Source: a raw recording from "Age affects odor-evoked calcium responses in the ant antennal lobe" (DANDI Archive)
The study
The authors image odour-evoked calcium signals in the antennal lobe of living clonal raider ants (Ooceraea biroi), about two weeks old (nurse-like) or two months old (forager-like). They give five general odorants, two alarm pheromones or paraffin oil solvent, with odours at 3% or 48%, to ask whether odour coding differs with age.

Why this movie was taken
It is one of many recordings in that set, not chosen for what it shows. A 61-day-old worker receives 3% 3-hexanone, a general odorant, triggered from 2.4 to 7.4 s. GCaMP6s in Orco-positive olfactory sensory neurons reports calcium in their axons in the glomeruli. Right antennal lobe; up is lateral, right is anterior, though the picture may be rotated or mirrored. Top row: mean of 4 planes, 25-70 µm deep; bottom: 4 planes, 85-130 µm. Left: fluorescence, with separate contrast for each row. Right: dF/F against the first 3 volumes (dark grey no change, brighter a rise, darker a fall). 40 volumes, 1.21 s apart, 0 to 47.18 s; 0.385 µm per pixel. Only 8 of 33 planes are used, so some glomeruli are missed. Planes are aligned in x and y only; depth motion and bleaching are uncorrected and can cause flicker, mottling or dimming.

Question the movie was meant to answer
Does calcium in the antennal lobe change when this older ant is given 3% 3-hexanone, and if so where, when and for how long?

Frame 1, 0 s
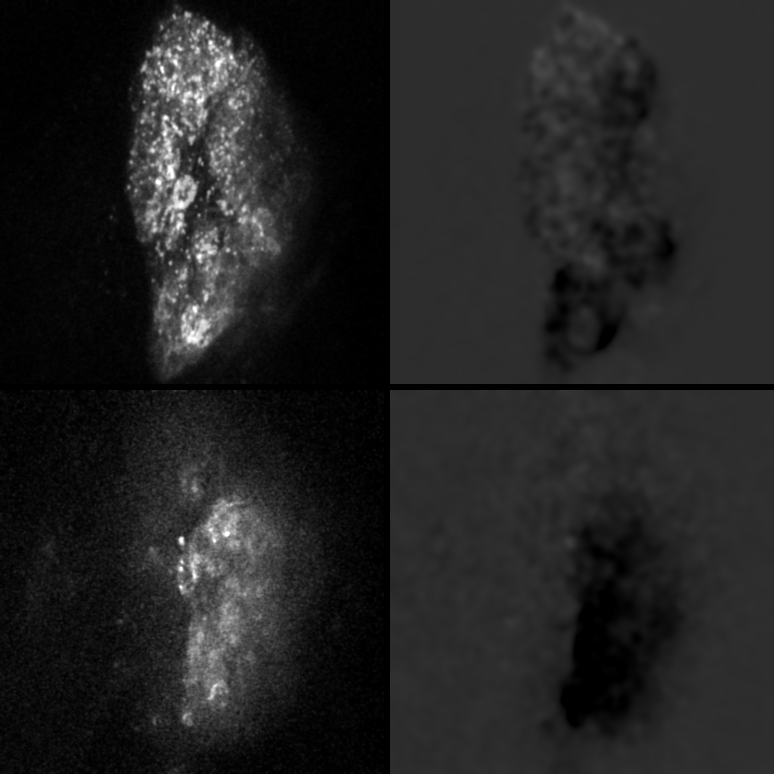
This is the right antennal lobe of a living forager-age raider ant, where olfactory sensory neurons from the antenna end in glomeruli. In insects, neurons sharing an odorant receptor generally converge on the same glomerulus; receptors work with the co-receptor Orco, and their opening makes the neuron fire. Calcium then enters the axon terminals and drives transmitter release onto projection and local neurons. GCaMP6s here reports that sensory input, not the output of the lobe. The experiment asks which glomeruli 3-hexanone recruits in an old worker, and for how long.

No odour has been triggered yet, so the terminals show resting fluorescence: bright, punctate axon endings pack the shallower lobe, with a few rounded glomeruli standing out around a darker core, while the deeper signal is dimmer and blurred, partly through light scatter.

Rest is not uniform, though. The deep neuropil and several shallow glomeruli toward the presumed medial end sit below the three-volume baseline, meaning they are brighter in one or both of the next two volumes. That could be spontaneous activity, depth motion, or a response starting in the third volume, at about 2.4 s, which would contaminate the baseline. This darkness therefore cannot be read as inhibition.

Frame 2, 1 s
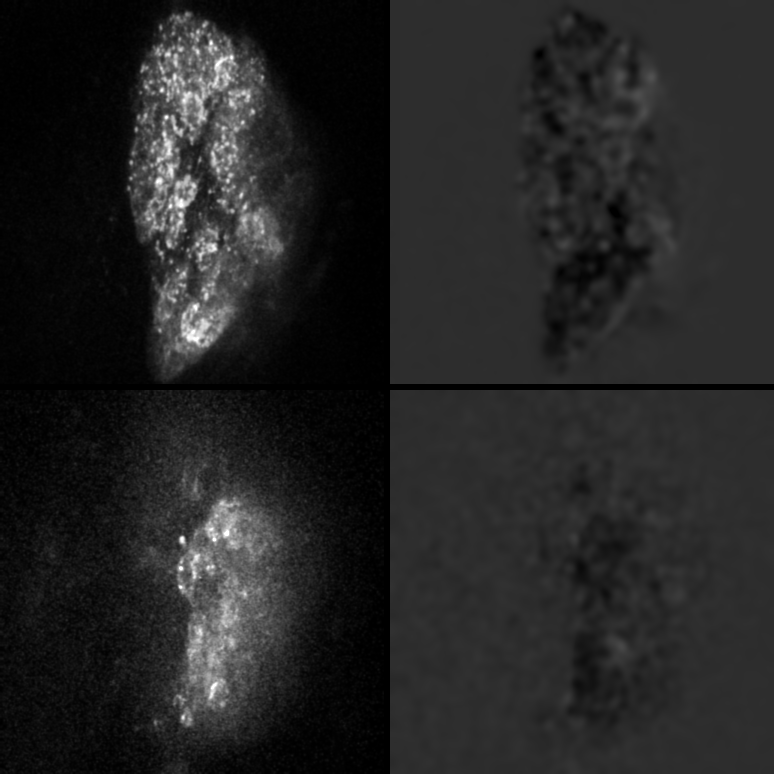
The sensory terminals are still without odour, so this interval shows how much the lobe's signal shifts unprompted. The deep neuropil climbs most of the way back toward baseline, while the shallow lobe becomes more mottled and dips, especially in its medial half. Opposite shifts at the two depths argue against one lobe-wide calcium rise. Rounded glomeruli also become newly distinct near the lateral end, and the large medial one looks fuller, so the tissue probably moved slightly in depth, bringing different axon endings into the sampled planes. Spontaneous firing could add to this, but nothing here isolates it.

The earlier dark areas can now be narrowed down: much of the deep neuropil and the medial shallow glomeruli are below baseline in both of the first two volumes, so the third, at 2.4 s, must be brighter there. Either odour-driven calcium entry begins in that volume or the tissue moves again; in both cases later rises there will be underestimated.

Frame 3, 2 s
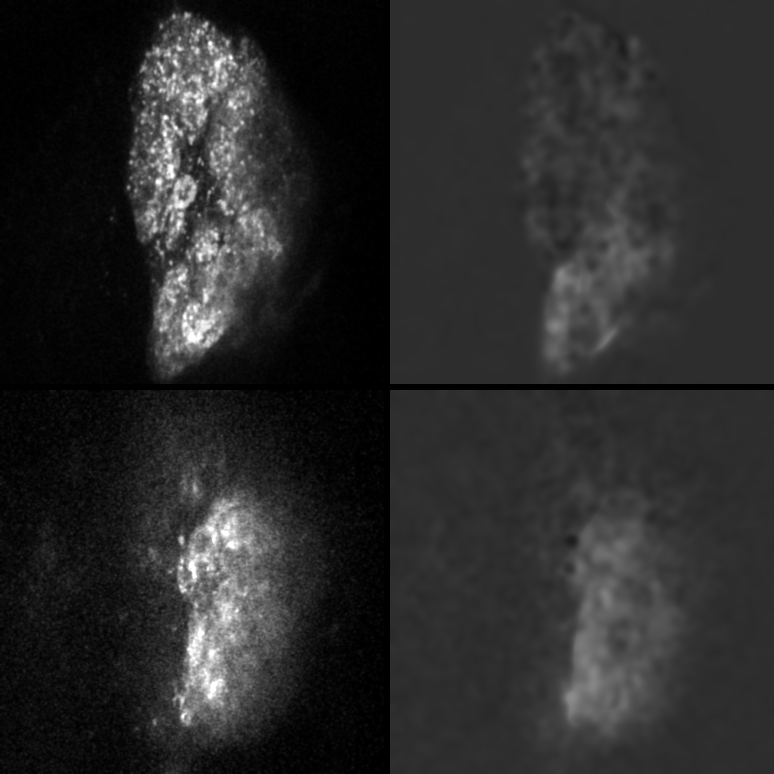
The sensory terminals now carry more signal at about the time the odour valve is triggered. The rise covers most of the deep neuropil and the medial part of the shallow lobe, while the shallow lateral half stays mottled around baseline. This confirms that the third volume lifted the baseline there, so the real increase over the first two volumes is larger than dF/F shows.

An early 3-hexanone response is possible: receptor opening would let axons fire and calcium enter their terminals, and GCaMP6s can report that within one volume. Still, odour needs time to reach the antenna, and the rise is diffuse rather than confined to particular glomeruli. The large medial glomerulus changes less than the tissue beside it. Puncta at the deep lobe's edge fade, and a thin bright rim appears beside that glomerulus, both signs of tissue shift. Movement in depth therefore probably contributes. A rise that persists and sharpens into glomeruli would favour odour input.

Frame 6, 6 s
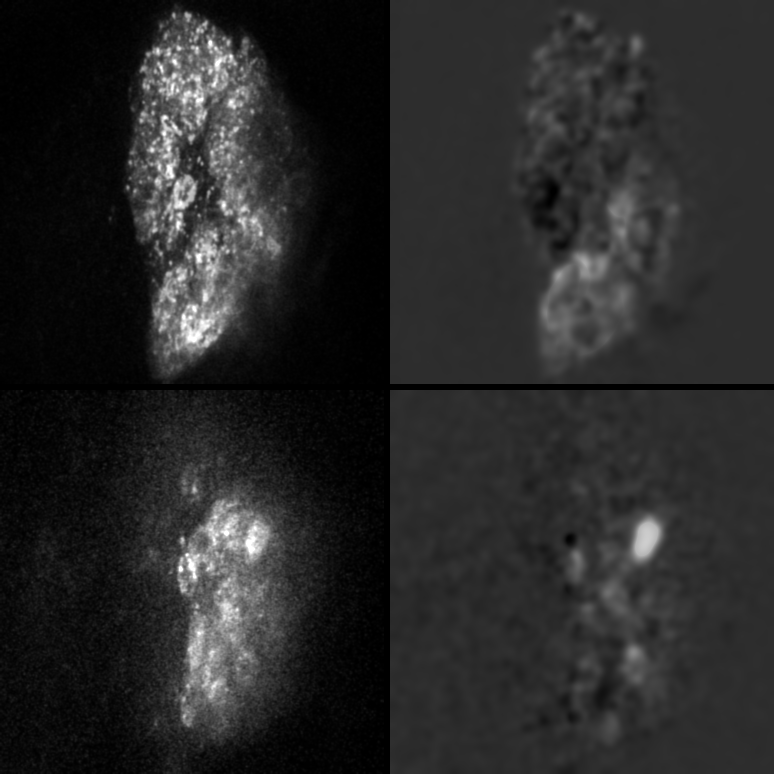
Sensory neurons ending in one deep glomerulus, at the lateral, anterior end of the lobe, are now strongly loaded with calcium, the first convincing response to 3-hexanone. At 3.6 s the glomerulus has risen no more than the neuropil around it; by 4.8 s it is about 90% above baseline and by 6 s more than 110%, a bright oval in raw fluorescence as well. Its sharp edge and continued climb during odour fit axons sharing one receptor and firing together, so the low dose probably recruits a receptor class tuned to this ketone. The delay of about 1.2 to 2.4 s likely includes odour travel to the antenna.

A second, weaker glomerulus, deep and more medial, rises at the same time: it stands some 20% above its surroundings from 4.8 s, and by 6 s its rounded outline shows in raw fluorescence too. Meanwhile the diffuse deep rise fades, which points to movement rather than odour onset, so the responding glomerulus's baseline looks odour-free. Shallow neuropil rises medially and falls laterally in mottled patches, which could reflect depth shift, although one compact medial patch strengthens at 6 s.

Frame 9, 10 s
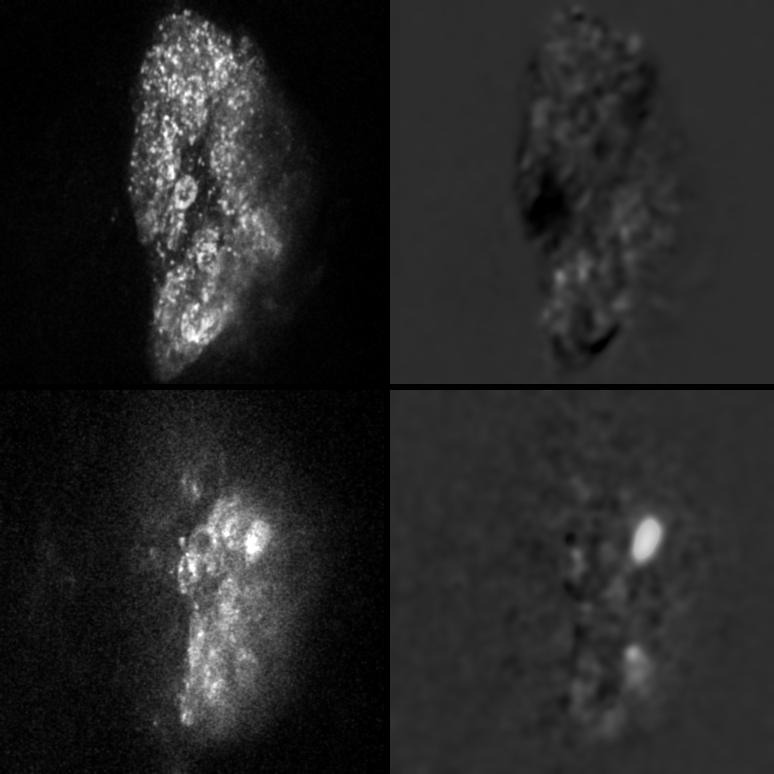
The axons in the deep lateral glomerulus keep gaining calcium to the end of the odour pulse and just past it: the oval climbs through 7.3 s, peaks at about 130% above baseline at 8.5 s and has barely fallen at 9.7 s, about 2.3 s after the trigger ended. GCaMP6s decays over roughly a second or more, and odour clears late at the antenna, so this late peak may come from slow sensor kinetics, lingering ketone or continued firing; the movie cannot separate these. The immediate neighbours remain near baseline, so input stays selective.

The deep, more medial glomerulus follows the same course at lower strength: it is brightest at 8.5 s, almost 40% above its surroundings, with a rounded outline in raw fluorescence. Rising and peaking together with the lateral glomerulus makes it a probable second responder.

The broad shallow medial rise, in contrast, fades to mottling, and a dark crescent appears along the large medial glomerulus, which favours tissue movement. A shallow posterior patch sinks further below baseline, reaching about -20%; movement probably explains it too, although reduced firing cannot be excluded.

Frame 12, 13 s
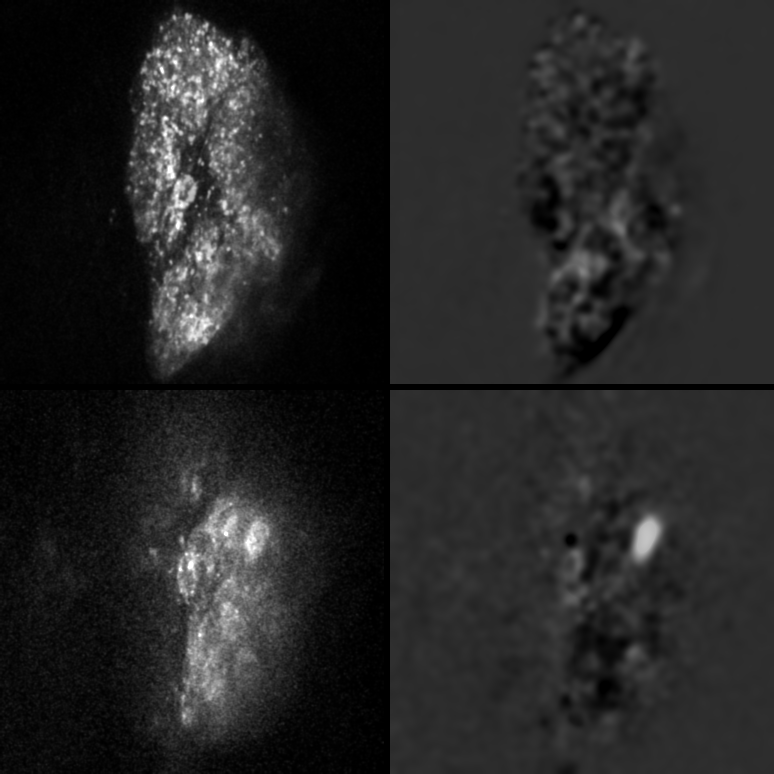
The axon terminals in the deep lateral glomerulus are beginning to lose calcium, but slowly. Their oval falls by about 30% from its peak by 13.3 s, and in raw fluorescence it softens, yet it still stands far above its neighbours almost 6 s after the trigger ended. GCaMP6s decay alone would probably have removed more of the signal by now, so lingering ketone, continued firing or slow calcium clearance from the terminals is likely to contribute.

The deep medial glomerulus holds about 30% above its surroundings to 12 s, then drops to roughly half that by 13.3 s as the neuropil around it darkens; it is weaker but not silent. The tissue shifts at about 10.9 s: shallow mottling sharpens abruptly and stays, the dark crescent at the medial edge widens, and the large medial glomerulus loses its outline. A small posterolateral patch lights up with that shift and fades by 13.3 s, so it is more likely displaced axon endings than odour input. The shallow posterior dark patch also breaks up, making reduced firing less likely there. A compact shallow medial patch brightens in the same step, which leaves movement and odour input entangled.

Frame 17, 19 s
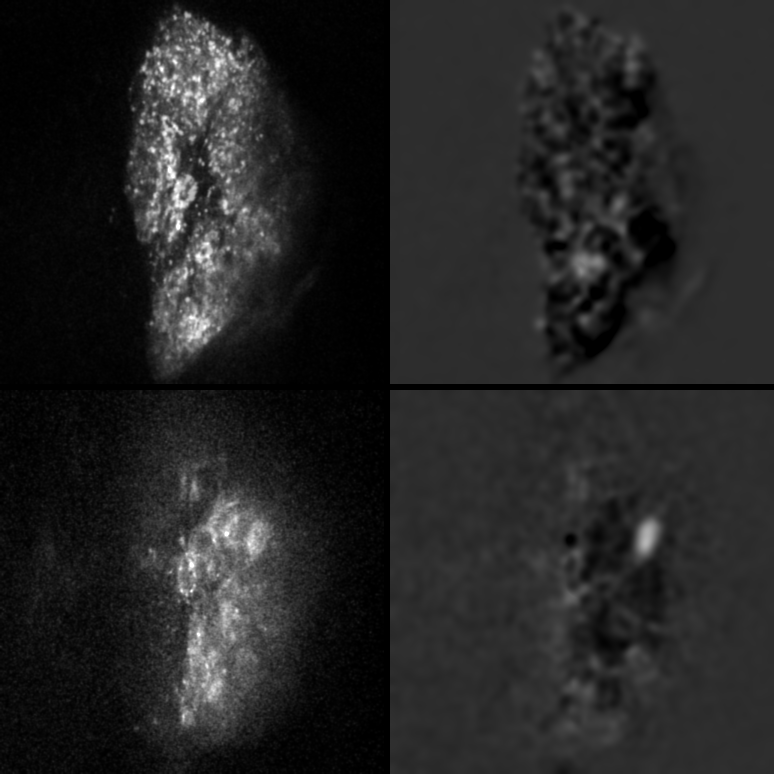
The axon terminals in the deep lateral glomerulus keep clearing calcium gradually, with no renewed rise. Their dF/F oval dims and narrows from about 16 s, and in raw fluorescence the glomerulus fades toward its neighbours' level, yet it remains the strongest deep signal about 12 s after the trigger ended, still more than 50% above baseline. A tail this long is hard to explain by GCaMP6s decay alone; probably some ketone remains at the antenna and keeps these neurons firing, or their terminals extrude calcium slowly. In Drosophila too, calcium in sensory axons can outlast an odour (PMC5960692).

The deep medial glomerulus declines alongside it, from about 20% to 14% above its surroundings by 19 s; it only looks lost because the neuropil around it has sunk below baseline.

The shallow lobe is mainly moving. The dark crescent along its medial edge disappears by 17 s and returns at 19 s, as the anterior edge darkens and a faint streak appears outside it. Such abrupt, reversible edge changes fit tissue displacement rather than inhibition. A small shallow medial patch stays raised but fluctuates with these shifts, so from this trial alone it is only a possible responder. Another 3-hexanone trial in this ant shows a rise at the matching place.

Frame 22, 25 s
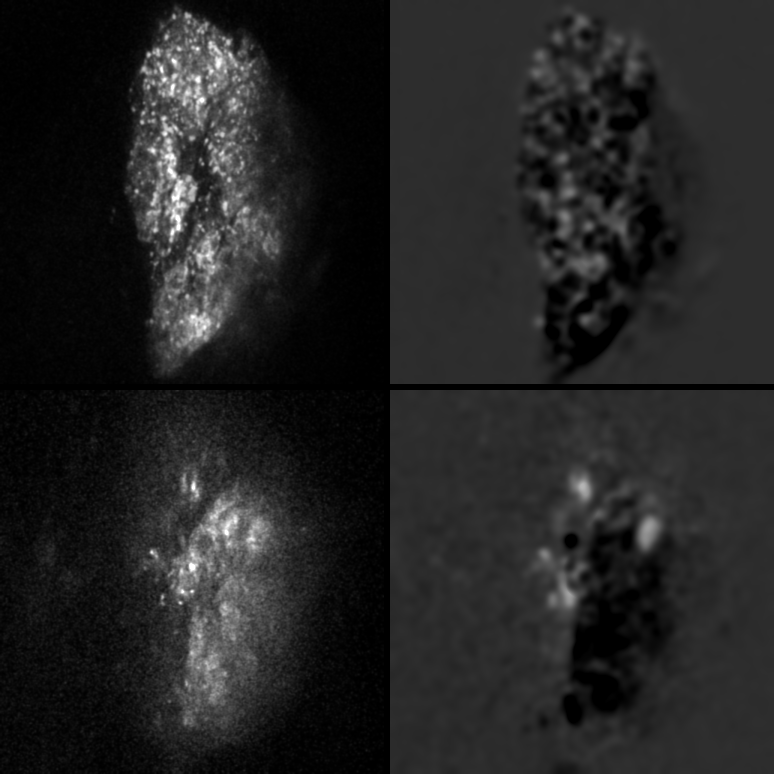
The deep lateral glomerulus's sensory axons still hold raised calcium, 18 s after the trigger ended. Their dF/F oval barely declines from 21 to 24 s, at about 50% above baseline, then dims and shrinks at about 25 s. The near-plateau refines my picture of steady clearance: lingering odour or slow calcium extrusion could sustain it, but a changed sampling depth could also leave a lasting offset. The deep medial glomerulus keeps a small excess, about 10% over its surroundings, until 24 s.

The last step coincides with tissue movement, so it cannot be read as the axons suddenly falling silent. The deep medial neuropil darkens from about 22 s and most strongly at 25 s, as sharp puncta appear along the posterior edge and the ring-like shallow glomerulus loses its hollow outline. Shallow mottling eases at 22 s, then returns.

Bright posterior patches also emerge, one in the posterolateral neuropil building from 21 s. It is the same patch that flashed with the tissue shift at 11 to 12 s. Spontaneous firing is possible, but its lateness and the accompanying shift make new axon endings entering the planes likelier than a delayed 3-hexanone response. The medial darkening is likewise poor evidence for inhibition.

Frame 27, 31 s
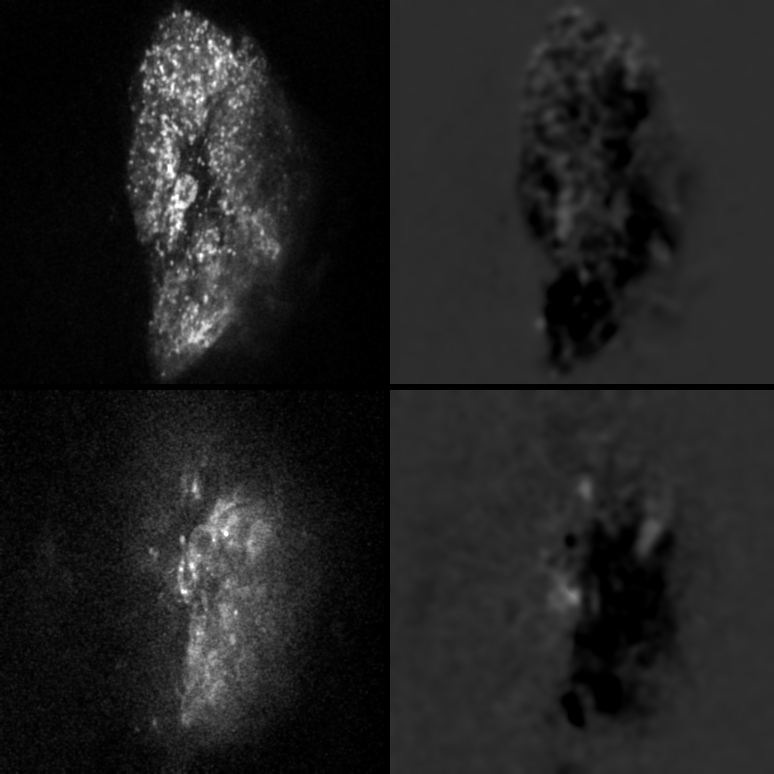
The sensory axons in the deep lateral glomerulus still report raised calcium about 24 s after the trigger ended, but the excess is now small. Their dF/F oval holds fairly well to 28 s, then dims and narrows to a faint streak by 31 s. Calcium clearance probably contributes, but the surrounding deep neuropil darkens over the same volumes, so part of the decline is likely a shared loss from depth shift or bleaching. The true end of the response to 3-hexanone is therefore uncertain.

The posterolateral patch collapses at about 28 s, is absent at 29 and 30 s, and weakly returns at 31 s. The ring-like shallow glomerulus regains its hollow outline from 28 s as shallow mottling eases, which strengthens the case that tissue movement, rather than delayed odour input, made that patch.

The shallow medial end darkens broadly from 29 s, crossing glomerular borders. With a raised baseline there, this is poor evidence for reduced firing.

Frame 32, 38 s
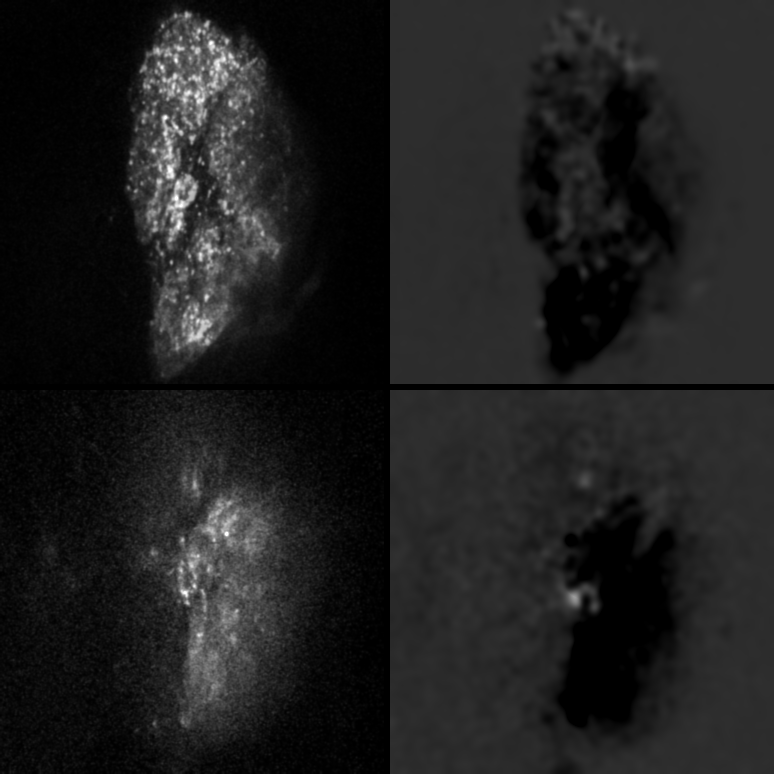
The sensory axons in the deep lateral glomerulus have almost lost their measurable response to 3-hexanone, about 30 s after the trigger ended. Their dF/F streak holds at 33 s, fades from 34 s, and by 38 s is only a notch slightly below baseline. Because the surrounding deep neuropil is further below baseline, and the glomerulus is still faintly outlined in raw fluorescence, some calcium may remain: relative to its surroundings it is up by roughly a fifth. Reaching zero here therefore does not date the end of the response.

The deep darkening spreads abruptly at 34 s, eases slightly at 36 s and returns, crossing glomerular borders. At the posterior edge, a ring of axon endings breaks into separate puncta from 35 s, so a depth shift probably contributes, on top of possible bleaching and the raised baseline; coordinated silencing of many receptor classes is less likely. The posterolateral patch flickers with no link to odour, while a separate small spot on the posterior edge stays bright throughout, probably shifted axon endings. The shallow medial end stays dark. No new glomerulus is convincingly recruited.

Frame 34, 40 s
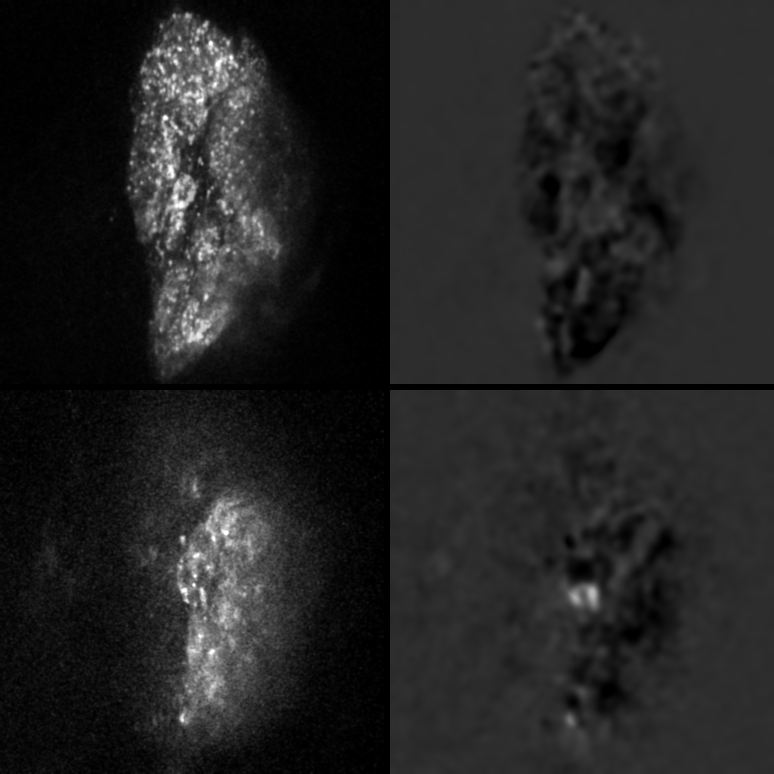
The lobe's apparent loss of calcium reverses, while the sensory axons of the deep lateral glomerulus show no renewed response. Deep neuropil begins to recover at 39 s and is only patchily below baseline by 40 s, when the shallow medial end also brightens. Bleaching cannot reverse like this, so it can explain at most part of the recent darkening; a change in tissue depth is the likelier main cause. A shared return of spontaneous firing remains possible, but the recovery crosses glomerular borders at both depths.

This also tests whether the darkening was hiding a sizeable odour signal. As the surroundings recover, the deep lateral glomerulus remains only a faint streak close to baseline, less than 10% above its neighbours, so any residual calcium is small.

The deep posterior patch becomes a compact bright pair beside a dark spot, matching sharpened axon endings. That pairing fits local displacement better than a glomerulus recruited over 30 s after 3-hexanone.

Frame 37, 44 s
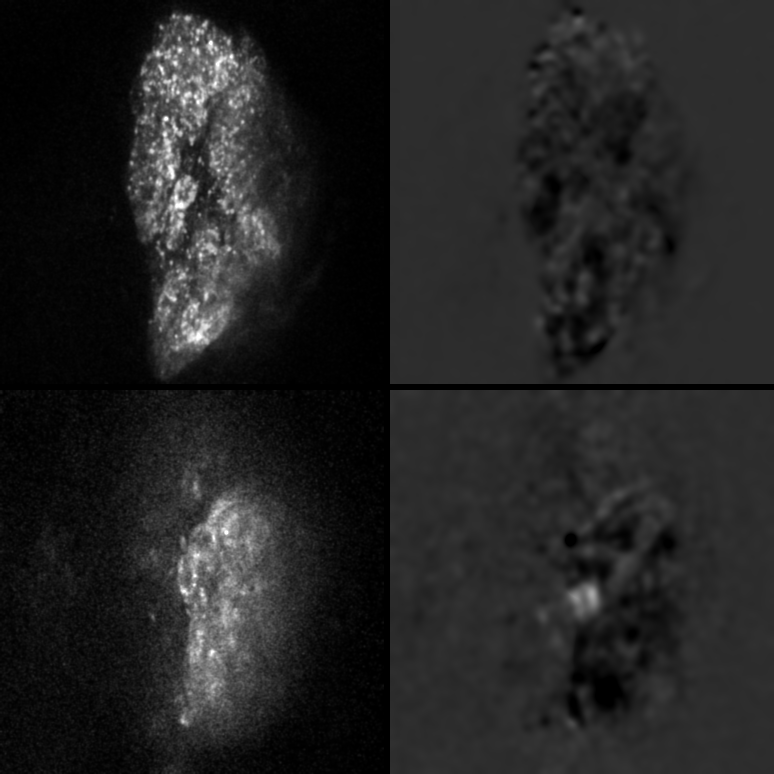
The sensory axons of the deep lateral glomerulus stay essentially at rest, over 36 s after the trigger ended. Only a faint diagonal streak near baseline remains, and it does not strengthen as its surroundings change, so 3-hexanone leaves little measurable calcium there and causes no late rebound.

The recovery seen at 40 s slips back at depth: the deep medial neuropil darkens again by 42 s and is still below baseline at 44 s. The shallow lobe instead darkens in mottled patches at 41 to 42 s, then eases toward baseline, its medial crescent narrowing. This mismatch between depths argues against shared firing or steady bleaching and fits continued tissue movement.

The deep posterior patch lasts through every volume, as the spot there has for many seconds. It softens from a sharp pair into a dimmer block as the nearby axon endings blur, so shifted endings remain likelier than odour input, although spontaneous firing cannot be excluded.

